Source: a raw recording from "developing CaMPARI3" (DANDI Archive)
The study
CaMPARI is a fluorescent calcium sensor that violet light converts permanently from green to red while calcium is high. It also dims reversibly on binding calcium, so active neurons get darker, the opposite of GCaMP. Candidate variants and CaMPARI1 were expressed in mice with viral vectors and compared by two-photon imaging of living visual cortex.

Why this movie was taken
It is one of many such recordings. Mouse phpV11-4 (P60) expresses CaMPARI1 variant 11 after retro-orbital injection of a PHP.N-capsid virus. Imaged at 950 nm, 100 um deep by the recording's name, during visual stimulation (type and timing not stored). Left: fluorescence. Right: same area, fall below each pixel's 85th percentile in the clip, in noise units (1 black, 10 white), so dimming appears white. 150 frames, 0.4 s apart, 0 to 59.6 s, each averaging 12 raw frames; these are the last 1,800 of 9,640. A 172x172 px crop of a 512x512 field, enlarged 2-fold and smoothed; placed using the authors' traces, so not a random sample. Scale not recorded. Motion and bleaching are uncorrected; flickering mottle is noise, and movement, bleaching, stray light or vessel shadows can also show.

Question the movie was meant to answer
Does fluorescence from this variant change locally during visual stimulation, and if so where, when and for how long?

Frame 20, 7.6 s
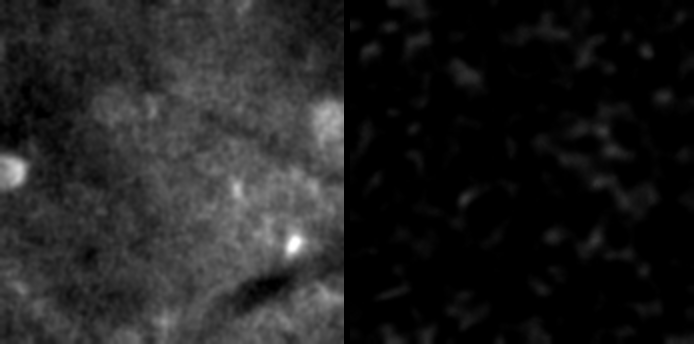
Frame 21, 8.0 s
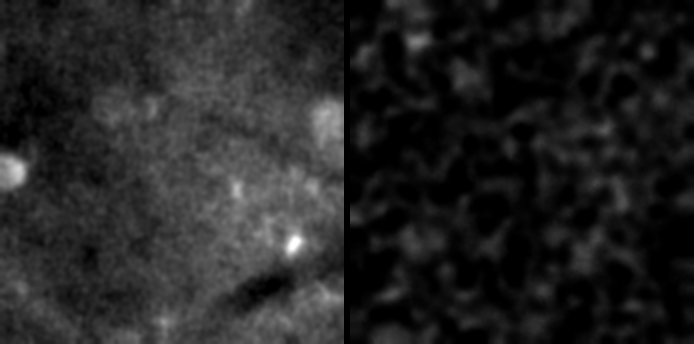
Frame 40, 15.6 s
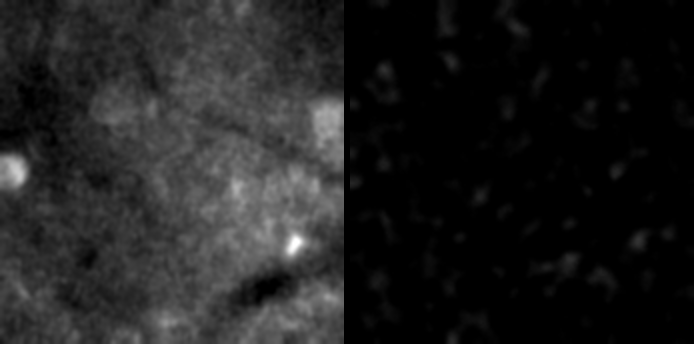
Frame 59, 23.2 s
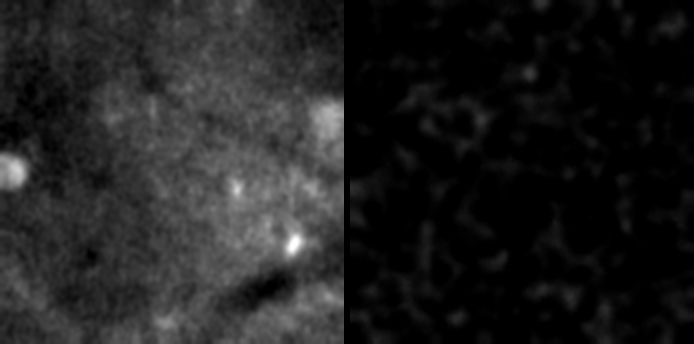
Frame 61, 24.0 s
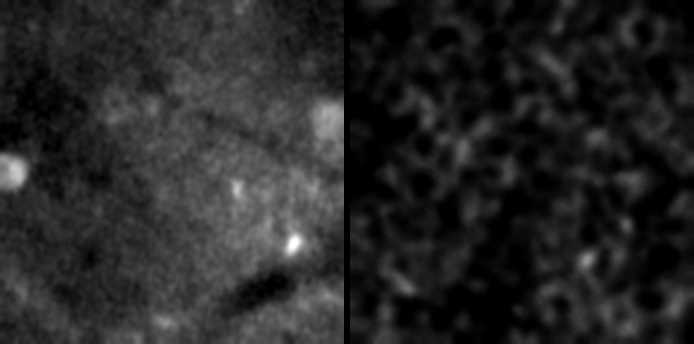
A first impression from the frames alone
Most tissue-wide dips fall near an 8 s grid, a possible hidden stimulus clock. Seen: the tissue is nearly free of dimming at about 6.8, 14 to 16.8, 22.0, 30.4, 38.8 and 54.4 to 55.2 s. Dimming then builds from about 7.6 to 8.0, 23.2 to 24.0, 31.6 to 32.0, 39.6 to 40.4 and 55.6 to 56.0 s. These five onsets lie close to multiples of 8 s. The clip spacing (12 raw frames per 0.4 s) makes 9,640 raw frames about 321 s, close to forty 8 s trials. Known: mouse V1 grating protocols commonly alternate a few seconds of blank with a few seconds of grating. Inference: the shared dips may be locked to trials rather than random drift. The two best soma episodes, starting at about 24.4 and 31.6 s, would begin near stimulus onset and start to recover a few seconds later. Against it: no clear dip near 16 or 48 s, one strong dip off the grid at 44.8 s, and a grid noticed after the fact. Trial-locked movement or stray light could also keep the rhythm.

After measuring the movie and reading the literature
Brain tissue may dim on an 8-second clock
A patch of mouse visual cortex dims by about 2 to 4% at five of seven beats of an 8 s cycle, and one other recording out of five clearly shares the beat; it is probably the ordinary calcium response to each visual stimulus, but no stimulus log or movie without stimulation was available to prove it.

No stimulus log, unstimulated movie or full-length trace was available, and this clip alone does not establish a clock: with correction for scanning periods, 8 s is best but p=0.19.

What is seen: the field mean falls at five of seven beats of an 8 s cycle, by 1.6 to 4.2%, with a peak-to-trough time of about 1.6 to 2.8 s. Two beats are missed, and a strong dip at 44.8 s and a weaker one at 18.8 s are off the beat. Tested as a list of times, all seven detected falls give p=0.14.

The more useful test lies outside the clip. Each excerpt has a known starting raw frame and the record gives 30 frames/s, so a stimulus clock should give one phase across recordings. In one other movie of five, from another mouse, falls come at about 4, 12, 20 and 28 s of the recording. The phase taken from that movie alone predicts falls in this one at p=0.002 to 0.016. So the beat lies 4 s into each 8 s cycle from recording start; its closeness to multiples of 8 s in clip time is accidental.

This does not extend to the dataset. Pooling all six gives p=0.005 to 0.013, but without these two movies p is 0.86 to 0.94. One movie is suggestive, two are not significant, including the same mouse's other recording, and one has the opposite sign.

The literature supplies a plausible schedule. PMC9871923 describes CaMPARI1 recording at 950 nm and 30 frames/s with eight directions, 4 s gratings, 4 or 8 s of gray and five repeats. Forty 8 s trials last 320 s; this file lasts 321.3 s. That it was used here is inference, and that text puts the grating first whereas our phase suggests gray first.

The cause of the dips is untested. Lateral movement and focus do not follow them; stray light should remove equal amounts everywhere, but loss grows with brightness. The right soma dims beyond its neuropil on six of seven beats, which argues against gain change, yet most bright objects show no such excess and the left soma goes the other way. Vessel shade dims too, so blood volume may contribute. Calcium in neuropil is likeliest: PMC5519560 reports reliable, coherent responses to gratings, stronger under light anaesthesia.

Averaging and detrending cannot create a shared phase, though the excerpts were chosen for dips and I saw the traces before fixing the phase.

Conclusion: a stimulus-locked response in this movie and one other is more likely than not (about 68%), and it would be ordinary biology.

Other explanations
1. Spontaneous anaesthetic slow events falling near the grid by chance. For: family-wise p=0.19 in this clip, off-beat 44.8 s dip, no pooled effect in the other four movies. Against: phase agreement with rec_15979823 and match to a published schedule. As sole cause about 22%. Anaesthesia in this recording is assumed from sister papers.
2. Stimulus-evoked blood volume darkening the tissue. For: the vessel region dims too (-4.45 units, correlation 0.81). Against: fall complete in about 2 s, one soma dims beyond surround. Main cause about 4%; contribution possible. The vessel is not a clean control, since out-of-focus light fills it.
3. Laser or detector gain change. For: near-proportional loss (-1.1 to -1.8%); four of five bright objects here show no large excess. Against: right soma excess, and the left soma correlates only 0.50 with the field. About 3%.
4. Trial-locked movement. Against: shifts under 0.03 raw px post minus pre, no sharpness link. Axial movement not excluded. About 2%.
5. Stray monitor light. Against: an equal additive loss is predicted, but loss grows from -2.8 to -8.1 units with brightness. About 1%.

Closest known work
Nearest: PMC9871923 (opened). Same: CaMPARI1, 950 nm, 30 frames/s, V1, cells dimming during 4 s gratings with 4 or 8 s gray. Differs: local AAV, original sensors, cells rather than whole tissue.
PMC5519560 (opened): mouse V1 neuropil responds to gratings more reliably than cells, is coherent across space (noise correlation about 0.82 under light anaesthesia) and stronger under light anaesthesia. Differs: OGB and GCaMP6s, which brighten.
PMC6202339 (opened): CaMPARI2, 950 nm, 30 Hz, 4 s grating plus 8 s blank, neuropil subtracted at r=0.6. Differs: 12 s cycle.
PMC10570384 (opened): 4 s grating plus 4 s gray, used for jGCaMP7s.
PMC3504086 (opened): evoked and spontaneous bursts in V1 under isoflurane, electrical.
Left as new: only that the timing of an unlabelled file may be recoverable from a dimming sensor's field signal.

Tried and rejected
Event-time test alone: too weak. Phase-shuffle across movies: p=0.066 at 240 frames, 0.028 at 241. Period scan with family-wise correction: p=0.19 here, 0.06 in rec_15979823, 0.97 to 1.0 for 8 s in the others. Pooling as proof of a dataset-wide clock: rejected, since removing two movies leaves nothing. Local cell dips in all movies: onsets scattered over the cycle; bright objects mostly show no beat-locked excess over neuropil (exceptions include the right soma here and one object each in rec_15979823 and rec_15978779, from about 30 tested, so some are expected by chance). Trial amplitudes against rec_15979294: no evident match. Vessel region in a check was misplaced; replaced in a check. Period of 240, 240.5 or 241 frames cannot be decided.
Could processing produce it? The 12-frame averaging and 0.4 s smoothing cannot make an 8 s rhythm or a phase shared between excerpts. Detrending does not. The percentile display amplifies shared dips, so I measured the left panel instead. The excerpt was chosen for a local dip, and that choice could favour active stretches; I looked at the traces before fixing the 4 s phase, so fixed-phase p values are optimistic.

